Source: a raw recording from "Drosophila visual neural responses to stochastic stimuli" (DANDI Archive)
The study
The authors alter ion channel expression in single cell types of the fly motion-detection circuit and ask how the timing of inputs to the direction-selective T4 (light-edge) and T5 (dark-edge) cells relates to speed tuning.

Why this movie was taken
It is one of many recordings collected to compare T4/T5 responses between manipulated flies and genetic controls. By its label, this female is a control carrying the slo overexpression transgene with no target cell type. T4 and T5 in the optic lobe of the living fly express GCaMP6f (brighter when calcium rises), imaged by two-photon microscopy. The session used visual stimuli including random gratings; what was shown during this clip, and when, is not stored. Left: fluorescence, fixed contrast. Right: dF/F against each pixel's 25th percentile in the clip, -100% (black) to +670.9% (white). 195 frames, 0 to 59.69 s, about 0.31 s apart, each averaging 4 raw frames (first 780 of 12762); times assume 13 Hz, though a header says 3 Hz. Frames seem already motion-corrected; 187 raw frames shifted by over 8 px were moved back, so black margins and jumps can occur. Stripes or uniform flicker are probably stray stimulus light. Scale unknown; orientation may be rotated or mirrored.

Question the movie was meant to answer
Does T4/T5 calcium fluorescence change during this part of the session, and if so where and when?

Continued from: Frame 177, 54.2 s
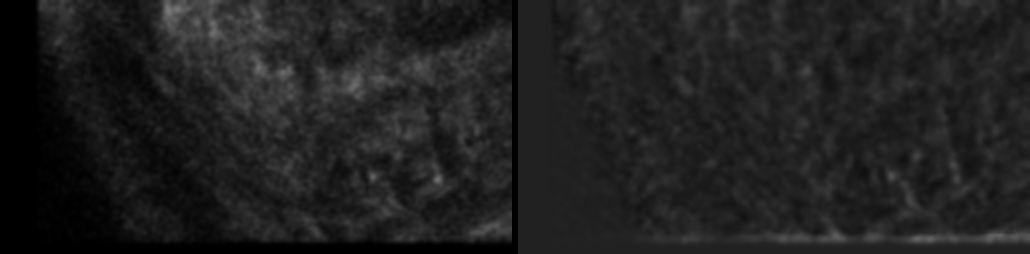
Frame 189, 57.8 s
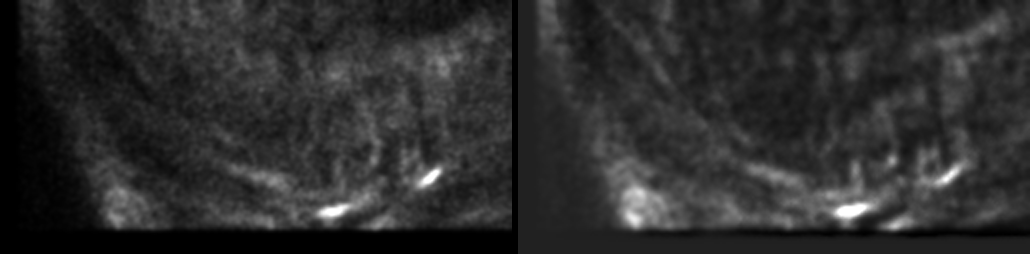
T4/T5 processes around the rounded profiles enter a new bout of calcium entry after near-rest through 56.6 s. A faint trace beside the profiles at 56.6 s is an intensely bright, tapered process by 56.9 s, together with the curved process at the lower edge. The main neuropil is recognisable and near baseline then. By 57.8 s the process beside the profiles shortens while the curved process strengthens, suggesting staggered activity in different cells.

The outer band's lower end brightens from 57.2 s to several times rest by 57.8 s, and the extension begins to respond. The image shifts, producing ridges, but these structures hold their places in the tissue, so calcium entry is the better explanation.

The onset comes 12.3 s after the last wave began. The set of active structures and their order closely match those from 8.3 s, 48.6 s earlier: curved process, profiles, band's lower end, then extension. Recurrence this exact is hard to get from spontaneous firing or movement, and suggests that a series of about four stimuli has started again, though none is recorded.

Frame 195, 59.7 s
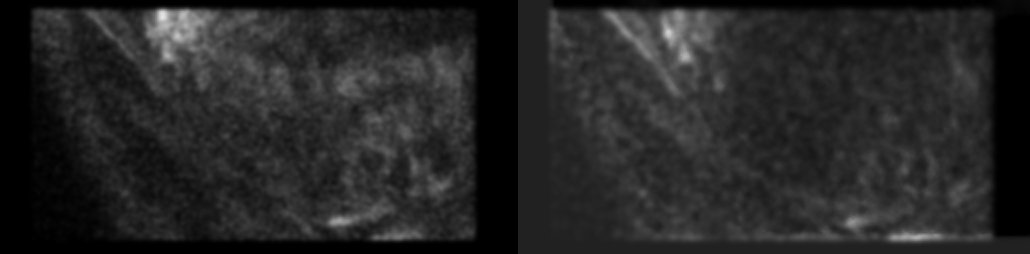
The T4/T5 bout moves from its first stage to its second, and a new response begins at the neuropil's upper edge. The intense processes around the rounded profiles fade from 58.5 s onward, and a patch in the neuropil's extension is bright from 58.2 to 58.8 s. The outer band's lower end peaks at 58.2 s, then its signal weakens and spreads upward by 58.8 s, with long neurites beside it bright at the same time. These structures keep their places in the tissue, so they are probably active and not displaced.

The main neuropil between extension and upper edge stays only weakly raised, so no strong wave links them. Instead, fresh activity appears at the upper edge by 59.1–59.4 s, and by 59.7 s a cluster there is strongly active with a thin process along the dark-strip border.

This cluster matches the one at 11.1 s, also about 2.8 s into its bout, which started an outward wave. The recurrence favours the same moving stimulus crossing the retinotopic map, though none is recorded. The clip ends before this response can travel or decay.

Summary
T4 and T5 cells compare the timing of light-edge and dark-edge inputs from neighbouring visual points. GCaMP6f reports the calcium entering as they depolarise. With no target cell type for slo, this control circuit should work normally.

After a modest rise at the start, the population rested until 8.3 s. Bouts then began at 8.3, 21.2, 32.6, 44.6 and 56.9 s. The first and second opened with processes around the rounded profiles or at the field edge, then sent a calcium wave outward from the neuropil's upper edge (10.8–13.5 and 23.1–25.5 s). The third and fourth were inward waves from the field edge (32.6–35.1 and 44.6–47.1 s). The outer band carried its own wave, downward at 11.4–12.3 s and upward at 33.5–34.8 s. A spot beside the profiles stayed active from 35.4 to 38.5 s, and its neighbours pulsed at 38.5, 41.8 and 43.4 s. The fifth bout repeated the first 48.6 s later and was cut off by the clip's end.

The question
Yes. T4/T5 fluorescence rises locally and transiently in both neuropil and outer band, in waves that take about 2.5 s to cross the neuropil. Periods such as 14–21, 27–32 and 53–56 s are near rest. The dF/F ridges come mostly from image alignment: tissue and scanned field usually shift together, and the responses keep their order when structures are followed in place.

The responses are probably visually driven. They recur about every 12 s, and four other recordings from the dataset, from other flies, brighten at similar times. Stimulus timing is not stored, so the movie cannot give visual direction or speed, or say whether T4 or T5 responded.

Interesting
1. Outward waves were strongest in the patch beside the profiles, inward waves in the neuropil's extension. These tracks could be lobula plate layers tuned to opposite directions. I am confident of the two directions, and moderately of the layers. Map each track with edges moving both ways.

2. The outer band responded strongly in the first, third and fifth bouts but hardly in the second and fourth, although waves crossed the neuropil in all four complete bouts. The band may hold dendrites of only T4 or only T5, with light and dark edges alternating. Confidence is high for the pattern, low for the cause. Show single-contrast edges and label T4 and T5 separately.

3. The compact spot lasted from 21.2 s to at least 24.3 s and the later one from 35.4 to 38.5 s, whereas neuropil patches in the waves faded within about a second. Calcium entry or clearance may differ between compartments, or these cells may have received longer drive. Confidence is moderate for persistence, low for cause. Label single cells and image dendrite, axon and soma together during brief flashes.

